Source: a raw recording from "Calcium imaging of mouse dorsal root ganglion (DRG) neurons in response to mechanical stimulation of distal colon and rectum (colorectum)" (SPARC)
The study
The authors removed mouse colorectum with its spinal nerves and attached dorsal root ganglia (DRGs, T12 to S1), kept them in Krebs solution at 32–34 °C, and stimulated the colorectum by distension, mucosal shear flow and chemicals, to characterise colorectal sensory neurons and locate them among the ganglia.

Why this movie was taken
It is one of many recordings collected to survey responses ganglion by ganglion. It shows the T12 DRG of mouse 20200826 (zymosan group; sex and age not given). "Lyr2" is probably one of several focal layers. The stimulus, read from the file name, is probably graded distension (steps from 15 to 60 mmHg); onset times are not recorded. VGLUT2 sensory neurons express GCaMP6f (brighter when calcium rises); only a small share of a ganglion's neurons serve the colon. Left: widefield fluorescence, reduced in size. Right: same field, aligned, showing each spot's rise over baseline relative to its surroundings (black none, white 7%), lightly smoothed; it hides field-wide changes, and movement, focus shifts or debris can light it up. Rings or crescents there during tissue shifts are probably dust. 175 frames, one kept in 7 of 1225, so brief events can be missed. No time stamps; complete recordings of this series last about 30–35 s. Scale unknown.

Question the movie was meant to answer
Do any neurons in this ganglion change their calcium signal during the recording, and if so, which, when and how?

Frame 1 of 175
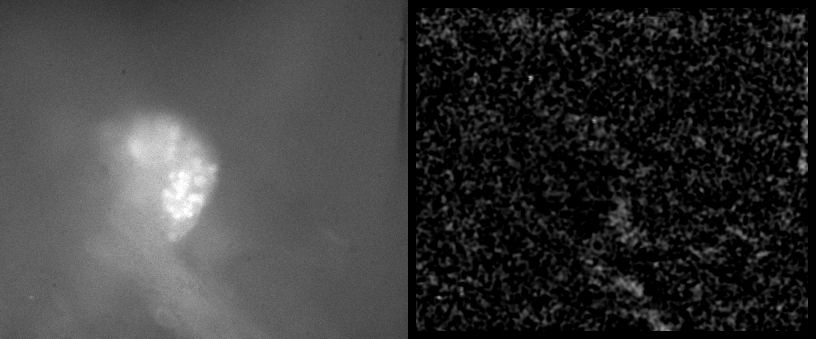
The T12 ganglion holds cell bodies of spinal sensory neurons, each sending one axon branch to the periphery and another to the spinal cord. Some of these axons reach the colorectum through its spinal nerves. From other work, stretching the gut wall opens mechanosensitive channels in the endings; spikes then travel to the ganglion and can invade the soma, where voltage-gated calcium channels open. GCaMP6f in the VGLUT2 neurons turns that entry into a brightening that rises quickly and decays over a few hundred milliseconds or longer. Probable stepwise distension will test which neurons here are driven by the colon, and zymosan treatment may have made such afferents more excitable, though one movie cannot show that.

At the start, no neuron stands out as active. A cluster of round somata glows toward the nerve end of the ganglion, but resting brightness mostly reflects indicator level and focus, so it does not mean firing. The hazier somata beside them probably lie outside this focal layer, and the pale band leaving the ganglion is probably its nerve or root. The change map has only diffuse patches near the ganglion's lower part and along that band, without soma-shaped spots, which fits slight tissue displacement better than calcium entry.

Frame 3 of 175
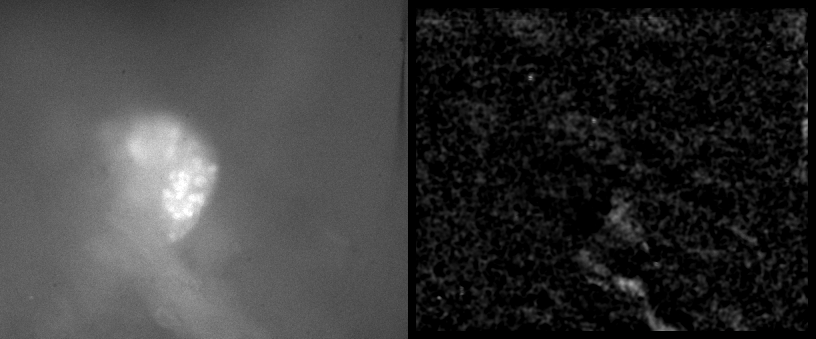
The T12 neurons remain without detectable calcium responses. Within the ganglion, neither the bright cluster nor the hazier somata beside it produces a compact, cell-sized rise, so there is no sign yet of spikes invading a cell body. Either the probable distension has not begun, or it is not driving the neurons in this focal layer; a brief single-spike transient could also fall between the kept frames.

The diffuse signal beside the lower ganglion and along the nerve persists and looks clearer mainly because the surrounding noise has faded. It follows the margin of the ganglion and one border of the nerve rather than filling individual somata or the whole axon bundle. That supports the earlier reading of slight displacement or a focus difference relative to baseline. Calcium entry in firing axons would more likely brighten the nerve's interior, although this map alone cannot exclude it.

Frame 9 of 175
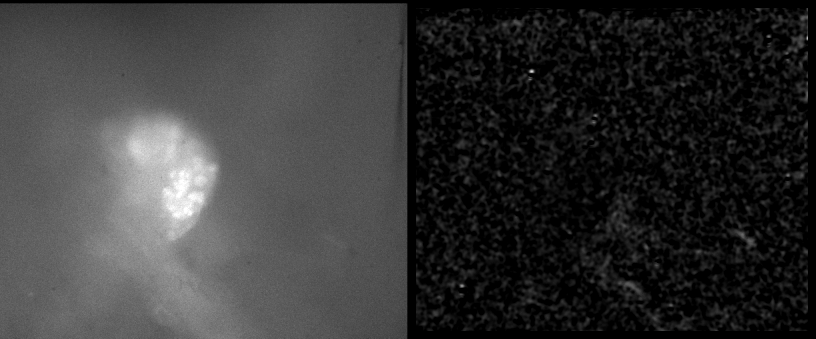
The T12 neurons still show no calcium response. None of the sharply focused somata, nor the hazier ones behind them, gains a compact rise, so there is no evidence yet that colonic afferent spikes are invading a cell body in this layer.

What changes is the tissue's position. The ganglion stays still until frame 7, then shifts over frames 8 and 9 by roughly a third of a resolved soma's width. The diffuse signals at the lower ganglion and nerve border fade as it moves, so they belong to the starting position; decaying axonal calcium could also fade, but would not move the tissue. So abrupt a start from rest is what the colon could do if a first pressure step pulled on its attachments. In this preparation's published protocol, computer-controlled valves step the pressure through 15, 30, 45 and 60 mmHg for 5 s each (PMC6513768). One shift cannot prove a step, since bath flow or handling could look the same. The isolated bright specks outside the ganglion stay fixed while the tissue moves, so they are probably dust.

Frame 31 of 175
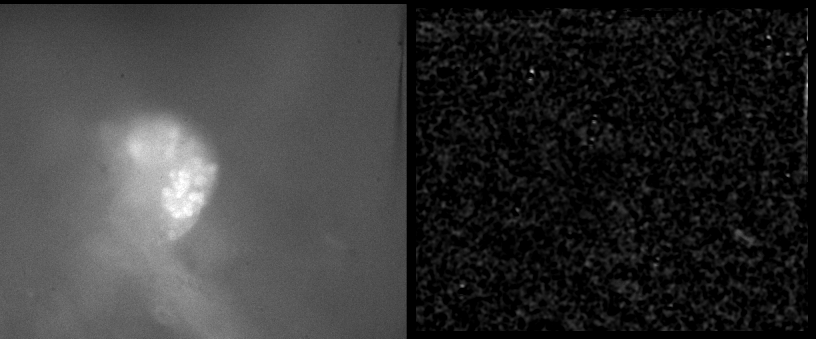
The T12 neurons stay quiet while the ganglion is held in its shifted position for the whole of this stretch, about 4 s if the recording has the usual length. It stays about two-fifths of a soma's width from where it began, with less than a tenth of a soma of wander. The sharply focused somata keep their resting glow. A faint, broad brightening along the lower edge of the hazier somata came with the move, but their opposite edge is dimmer, which is what a displaced cell gives rather than one filling with calcium.

The diffuse signal along the ganglion's lower margin and nerve fades to scattered traces and does not rebuild, because the tissue does not go back.

If this hold is the first pressure step, it is where low-threshold muscular afferents should already fire, since in other work they answer all four pressures (PMC6513768). Sustained firing is therefore unlikely in the neurons this layer resolves well, although isolated spikes could fall between kept frames. The stimulus itself is not reported here, so the step remains an inference.

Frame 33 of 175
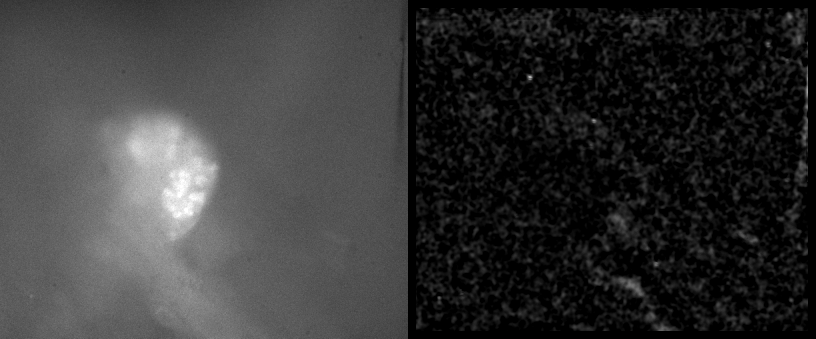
The T12 neurons stay silent as the ganglion moves back to where it began. Within two kept frames, roughly 0.4 s if the recording has the usual length, it regains its starting position to within a small fraction of a soma's width. The diffuse signals beside the lower ganglion and along the nerve border return with it, in the same places as at the start. None of the bright somata, nor the hazier cells beside them, gains a compact rise, so there is no sign of an off-response so far.

Signals that come back exactly when the tissue does are explained by position better than by renewed axonal calcium entry, though a small axonal contribution cannot be excluded. The shifted position lasted about 24 kept frames, 4–5 s. An abrupt start, a flat hold and an abrupt return resemble a pressure step being applied and released, probably the lowest one, more than a colonic contraction, which would usually rise and fall more gradually. A single episode does not settle it.

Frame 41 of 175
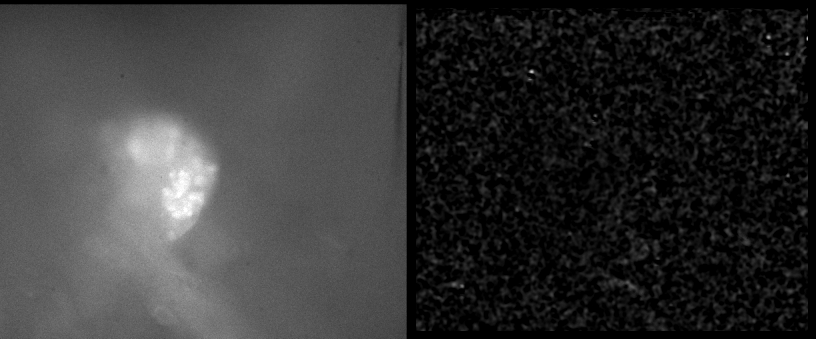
The T12 neurons remain without a detectable response while the ganglion rests at its starting position and is then shifted a second time. It sits there for about eight kept frames, roughly 1.5 s if the recording has the usual length, with the diffuse signals beside the lower ganglion and nerve border steady. Between frames 40 and 41 it moves again, in the same direction and by nearly as much as in the first hold, and those signals fade. Their fade marks the tissue leaving the position, which weakens the alternative of axonal calcium entry further.

No soma in the sharp cluster or among the hazier cells gains a compact rise during the rest or in the first frame of the new shift.

The second shift begins about 32 kept frames, or 6 s, after the first. A second pressure step is the likeliest cause, because the form repeats: still, abrupt shift, same direction. A slow contraction or uneven flow could still produce two such episodes.

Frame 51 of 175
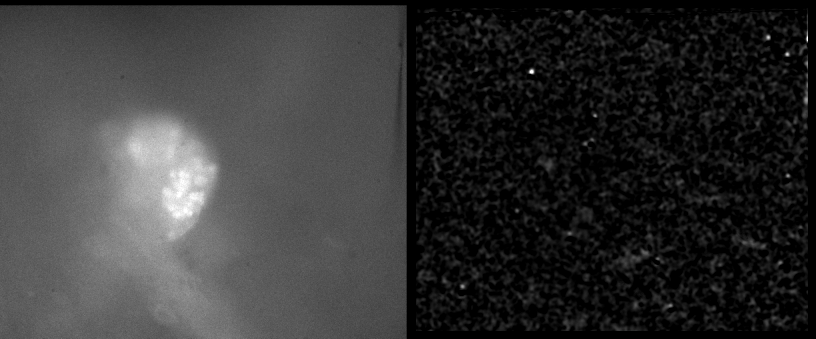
The T12 neurons still give no convincing calcium response over these roughly 2 s (assuming the usual recording length), while the ganglion is held in its second shifted position. It creeps slightly farther during the hold and ends about half a soma's width from where it began, a little beyond the first hold. That is what stretched tissue under a slightly larger, steady pull would do. Specks fixed outside the ganglion brighten because the tissue has moved past them, not because cells are active.

A weak signal appears on the nerve border closer to the ganglion than the patch seen at the starting position, and the strand outside the ganglion stays faint and unsteady. These structures move by different amounts from the ganglion, so they light up differently.

The broad patch along the lower edge of the hazier somata returns with this position, with a fainter one at the lower edge of the sharp cluster. Neither has a clear soma outline. If this is a second, stronger distension, any calcium response must be told apart from the movement that comes with it, by outlasting it or by filling a single soma.

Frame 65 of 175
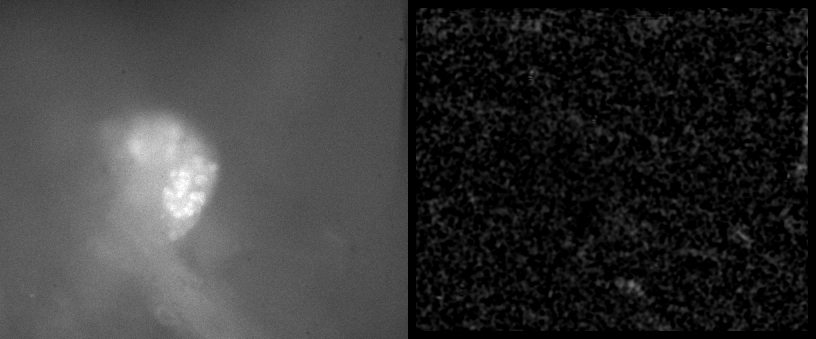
The T12 neurons show no calcium response as the second hold ends and the ganglion is released. For about 2.5 s (assuming the usual recording length) it keeps its shifted position, with the nerve-border signal and the patches over the hazier somata and lower sharp cluster weak but steady. Then, between frames 64 and 65, one kept interval or roughly 0.2 s, it springs back to its starting position. The specks dim, the patches in the ganglion are being lost, and the nerve signal reappears farther along the nerve, exactly where it lies whenever the tissue is at rest.

The two faint patches therefore follow position. A stretch-sensitive neuron could also stop firing at release, but GCaMP6f would then decay within one soma, whereas these broad patches come and go with signals elsewhere.

This hold lasted about 24 kept frames, the same as the first. Equal durations with abrupt edges point to a switched stimulus, probably distension, rather than spontaneous contractions. An off-response after the release has yet to be excluded.

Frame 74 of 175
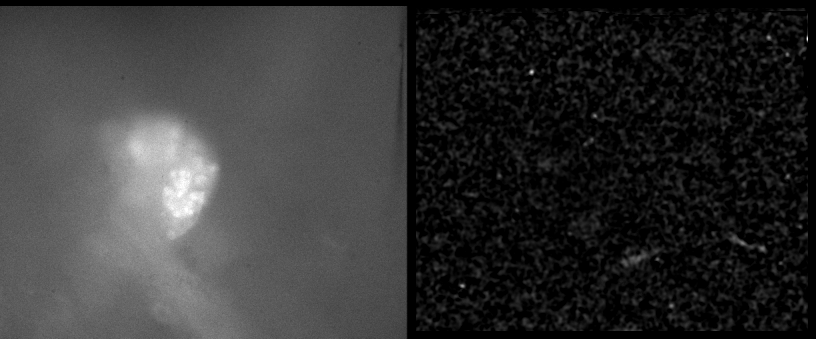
The T12 neurons show no off-response to the release. For about 1.5 s (assuming the usual recording length) the ganglion rests at its starting position, and no sharply focused soma gains a compact rise, although a fast, small transient could have been missed.

Over frames 73 and 74 the ganglion is shifted a third time, in the same direction and now by about two-thirds of a soma's width, farther than in either earlier hold. While it rests, the patch farther along the nerve border and the diffuse patch just outside the lower ganglion are both on. As it shifts, both fade and the nerve-side patch reappears closer to the ganglion. Patches that relocate with the tissue fit displacement better than axonal calcium.

One compact spot between ganglion and nerve lasts through the rest, but it lies off the somata near a dark speck, so it is probably debris. Repeated shifts of increasing size from the same resting position are what a rising series of distensions would produce.

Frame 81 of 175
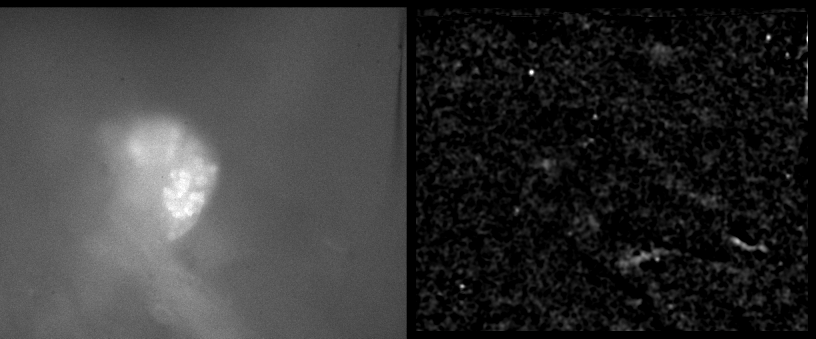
The T12 neurons give no convincing response over these 1.2–1.4 s (assuming the usual recording length), as the ganglion is held in its third and so far largest shift. It creeps only slightly, ending about four-fifths of a soma's width from its starting position. The nerve-border patch and the outside strand strengthen with it. Faint broad patches also emerge well off the ganglion, where no sensory somata are visible, so calcium entry into cell bodies cannot explain them all.

Within the ganglion, the patch over the hazier part rises quickly as the hold begins and then levels off, and the one at the lower edge of the sharp cluster returns too. That time course alone would suit a slowly adapting stretch-sensitive neuron out of focus. However, the patch brightens one edge of the hazy cells while their other edge dims, and it steps up together with signals off the ganglion. Displacement of those cells relative to the sharp cluster is therefore likelier. The sharply focused somata show no compact rise.

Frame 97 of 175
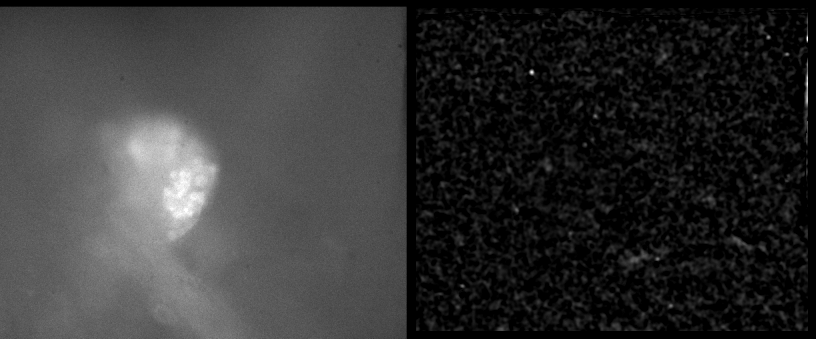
The T12 neurons stay silent for another 3 s or so (assuming the usual recording length), while the third hold continues and begins to end. The ganglion stays about three-quarters of a soma's width from its starting position until frame 96 and has only just begun to move at 97. The nerve-border patch, the outside strand and the patches in the ganglion are steady through the hold and start to fade together at the end.

The patch over the hazier somata deserves a careful reading, because it is stronger in each successive hold: about 0.8%, 1.0% and now 1.4% above its surroundings. A neuron encoding pressure could do this. But those cells also shift more, relative to the sharp cluster, as the displacement grows, and a shift of about a fifth of a soma's width accounts for roughly three-quarters of the contrast. A small graded response hidden in the remainder cannot be excluded.

The sharply focused somata, which would show a response best, remain at their resting level. If pressure has now risen above 30 mmHg, high-threshold afferents should also be firing in other ganglia, since in other work they answer from 30 mmHg upward (PMC6513768).

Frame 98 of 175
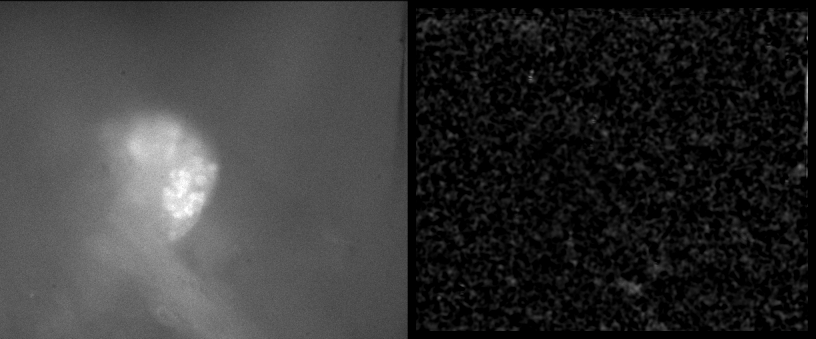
The T12 neurons remain silent as the third hold is released. Within one kept interval, roughly 0.2 s if the recording has the usual length, the ganglion returns most of the way to its starting position. The outside strand and the remaining trace on the nerve border near the ganglion are lost, and the resting patch farther along the nerve comes back. No soma, sharp or hazy, gains a compact rise, though an off-response has yet to be excluded.

The timing and size are informative. Three holds of about 24 kept frames each, separated by rests of about eight, have moved the ganglion by roughly 0.4, 0.6 and 0.8 of a soma's width from the same starting position. Equal durations with growing amplitude are what a timed series of rising pressures would give, and the published 5 s steps match the holds approximately (PMC6513768). A perfusion pump would repeat one amplitude, and colonic contractions would rarely be so evenly timed. If so, one larger step should follow after another rest of about 1.5 s.

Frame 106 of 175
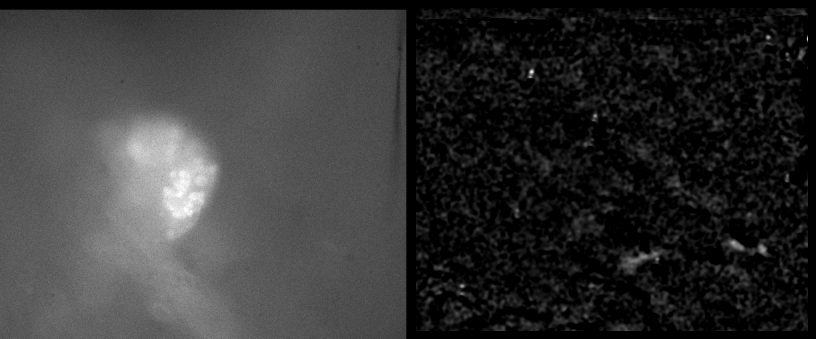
The T12 neurons give no off-response to the third release and none at the start of a fourth, larger shift: over about 1.5 s (assuming the usual recording length) no soma gains a compact rise, though small, brief transients could be missed. The ganglion completes its return by frame 101 and rests until 104. During frames 105 and 106 it is shifted by about one soma width, the largest so far. The patches farther along the nerve and just outside the lower ganglion fade as it leaves, while the nerve patch reappears closer to the ganglion and the outside strand brightens.

Weak patches over the hazy somata and the lower sharp cluster return with this position, as their displacement origin predicts.

A fourth step on schedule, larger again, makes graded distension the best explanation. It would then be the 60 mmHg step; in mice, colorectal pressure above about 20 mmHg is considered noxious (PMC6513768), so low- and high-threshold stretch-sensitive afferents should both be recruited wherever their cell bodies lie. None has visibly responded in this layer so far.

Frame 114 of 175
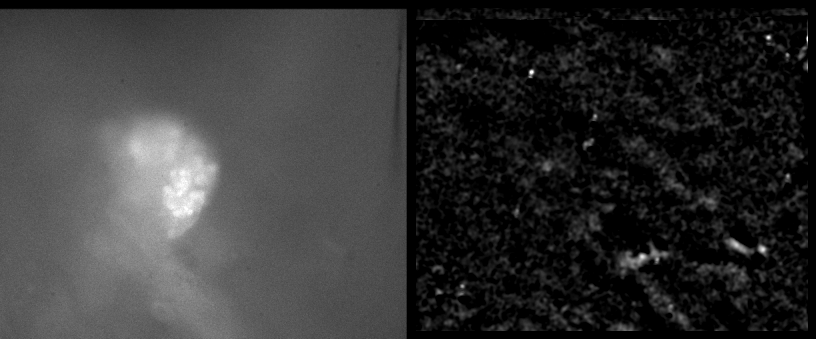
The T12 neurons stay silent in the first part of the fourth and largest hold, probably 60 mmHg. Over about 1.5 s (assuming the usual recording length), the ganglion stays about one soma width from its starting position. The nerve-border patch and the outside strand strengthen mostly in the first frames, then level off. A fainter trace extends farther along the nerve margin, and broad patches appear off the ganglion. All are stronger than in the third hold, and they include places where no somata are visible, so they scale with displacement rather than report calcium entry.

The patch over the hazy somata is also stronger, and switches on with the shift. It remains paired with dimming on the cells' other side, which favours displacement. Small spots near the ganglion's upper edge look smaller than the resolved somata, so they are probably debris.

No sharply focused soma gains a compact rise. Stretch-sensitive colonic afferents should respond most strongly at this pressure, so silence here is the strongest evidence so far against such a neuron in the well-focused part of this layer. If the earlier durations hold, release should come near frame 130.

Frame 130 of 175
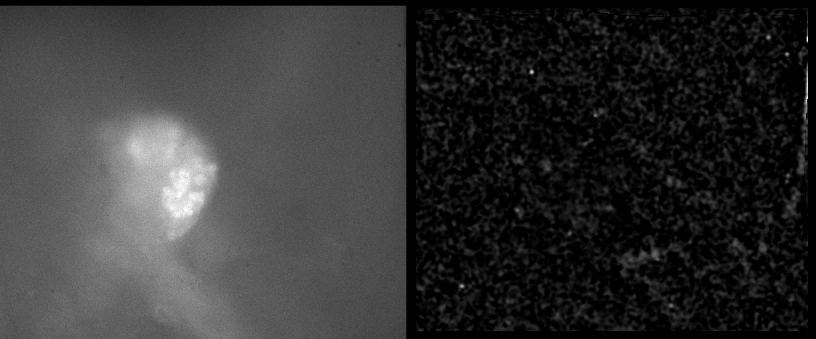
The T12 neurons stay silent as the fourth hold continues and its release begins. For about 2.5 s (assuming the usual recording length) the ganglion creeps slightly farther from its starting position, as stretched tissue does under steady load, and the nerve-border patch, the outside strand and the patches in the ganglion stay nearly steady. By frame 130, on schedule after another 24 kept frames, it has come about halfway back and those signals are falling together. No sharply focused soma gains a compact rise during the hold or the start of release; a soma brightening by about 5% for two kept frames would have stood out.

The patch over the hazy somata has now grown with every hold, to about 1.8% above its surroundings. A graded afferent firing in step with pressure would look similar in time. But a relative shift of about a quarter of a soma's width accounts for most of that contrast, so displacement is the better explanation and a small phase-locked response is not excluded.

Four equal holds of rising size make graded distension very likely the cause of the movement, although no pressure trace accompanies it.

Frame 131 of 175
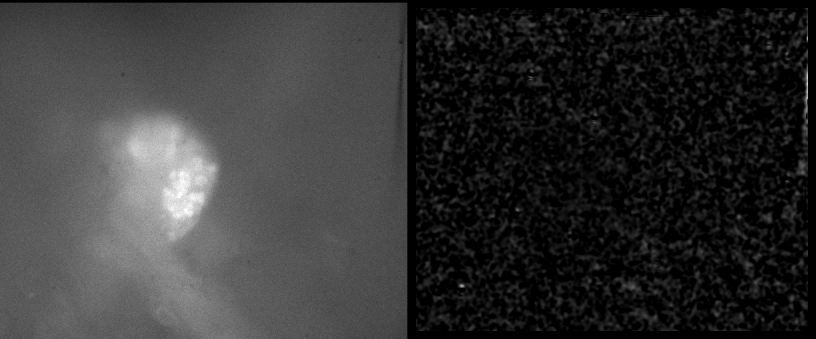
The T12 neurons remain silent as the fourth release continues. The ganglion is still returning at this frame, with roughly a quarter of its displacement left, whereas the three earlier releases were largely complete within one or two kept intervals. The trace on the nerve border near the ganglion is lost, and the resting patch farther along the nerve begins to come back. No soma, sharp or hazy, gains a compact rise, though an off-response could still follow.

A slower recovery after the largest shift is probably mechanical: tissue stretched farthest takes longer to relax, or the colon empties more slowly from a higher volume. A contraction on deflation could also slow it.

With four holds of rising amplitude complete, the published series of four pressures would be finished. If so, the ganglion should settle at its starting position and no fifth shift should come.

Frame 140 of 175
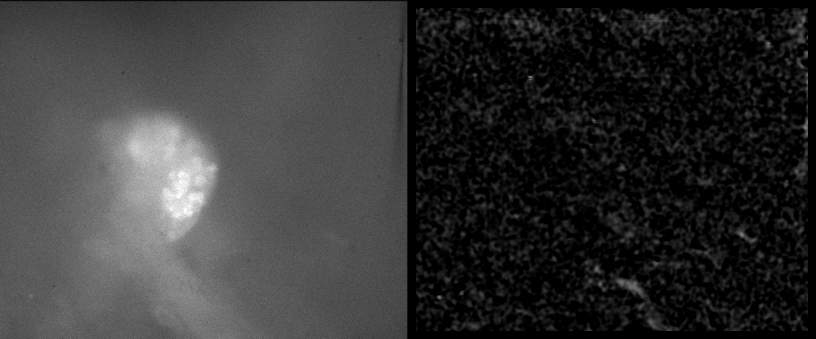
The T12 neurons give no off-response to the fourth release: over about 1.6 s (assuming the usual recording length) no sharply focused soma gains a compact rise, though small, brief transients could be missed. The faint signals around the hazy somata and just outside the lower ganglion are broad, without a soma outline.

The ganglion creeps the last part of the way home. It is still about a fifth of a soma's width from its starting position at frame 132 and about half that at 140, while the resting nerve-border patch and the patch beside the lower ganglion rebuild gradually. After the earlier, smaller holds the return was nearly immediate, so this slow tail fits viscoelastic recovery of the most stretched tissue, or slow emptying of the colon.

A fifth shift would have been due around frame 138 and does not appear, as expected if the series has only four pressures. Inflamed afferents can in principle keep firing after a strong stretch, but no resolved soma shows such after-discharge here.

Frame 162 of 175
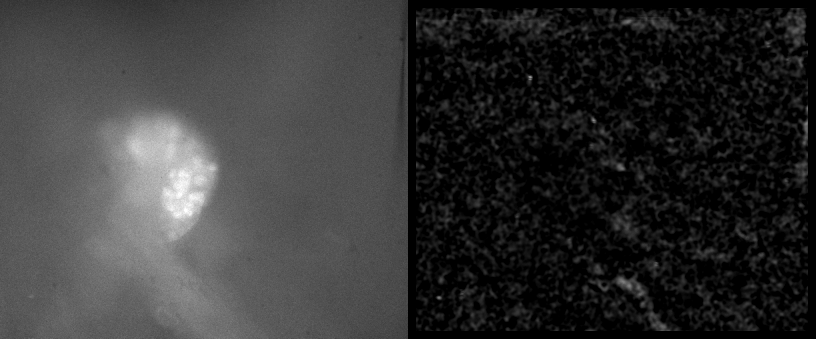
The T12 neurons give no convincing response over these 4 s or so (assuming the usual recording length), while the ganglion lies still at its starting position. There is no fifth shift, so the distension series has probably ended. The nerve-border patch and the haze beside the lower ganglion persist, as they do whenever the tissue rests.

One soma deserves watching. At the ganglion's free edge, a bright soma that protrudes from the cluster carries a faint compact spot through most of this stretch, fluctuating around 144–158 and clearest at 160–162, where it is about 2% above its surroundings. Firing after the noxious step could do this. However, the same cell lit up more weakly in the earlier rests and went dark in most of each hold, and its rise here is slow and small, about 1% relative to its neighbours, without the sharp onset GCaMP6f gives to a burst. A bright cell against a dark surround brightens in the map when it returns to one position, so displacement with slow focus drift or uneven bleaching is likelier. No other sharply focused soma gains a compact rise.

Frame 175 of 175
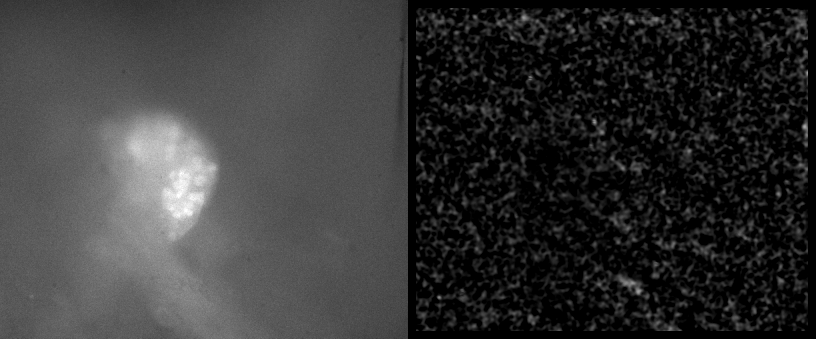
The T12 neurons reach the end of the recording without a convincing calcium response. The ganglion stays at its starting position to the last frame, so nothing further pulls on it. The protruding soma at the free edge keeps its weak spot nearly to the end, slightly fainter from about 171 and hard to judge in the noisier last frame. It neither starts nor stops sharply, and it belongs to the resting position, so it is probably not spiking; weak firing there remains possible.

Over the whole recording the somata dim together by about 4% when compared at rest, as does the background, which fits bleaching and gives no hint of a field-wide calcium rise.

So no neuron resolved here answered what was probably a complete series of four distensions. Anatomy offers a simple reason: tracing in mice finds only scattered distal-colon neurons at T12, with most in L6, while T12 serves the proximal colon more (PMC11263295). This layer may simply contain none. Brief transients, neurons out of focus and neurons tuned to shear or chemicals remain untested.

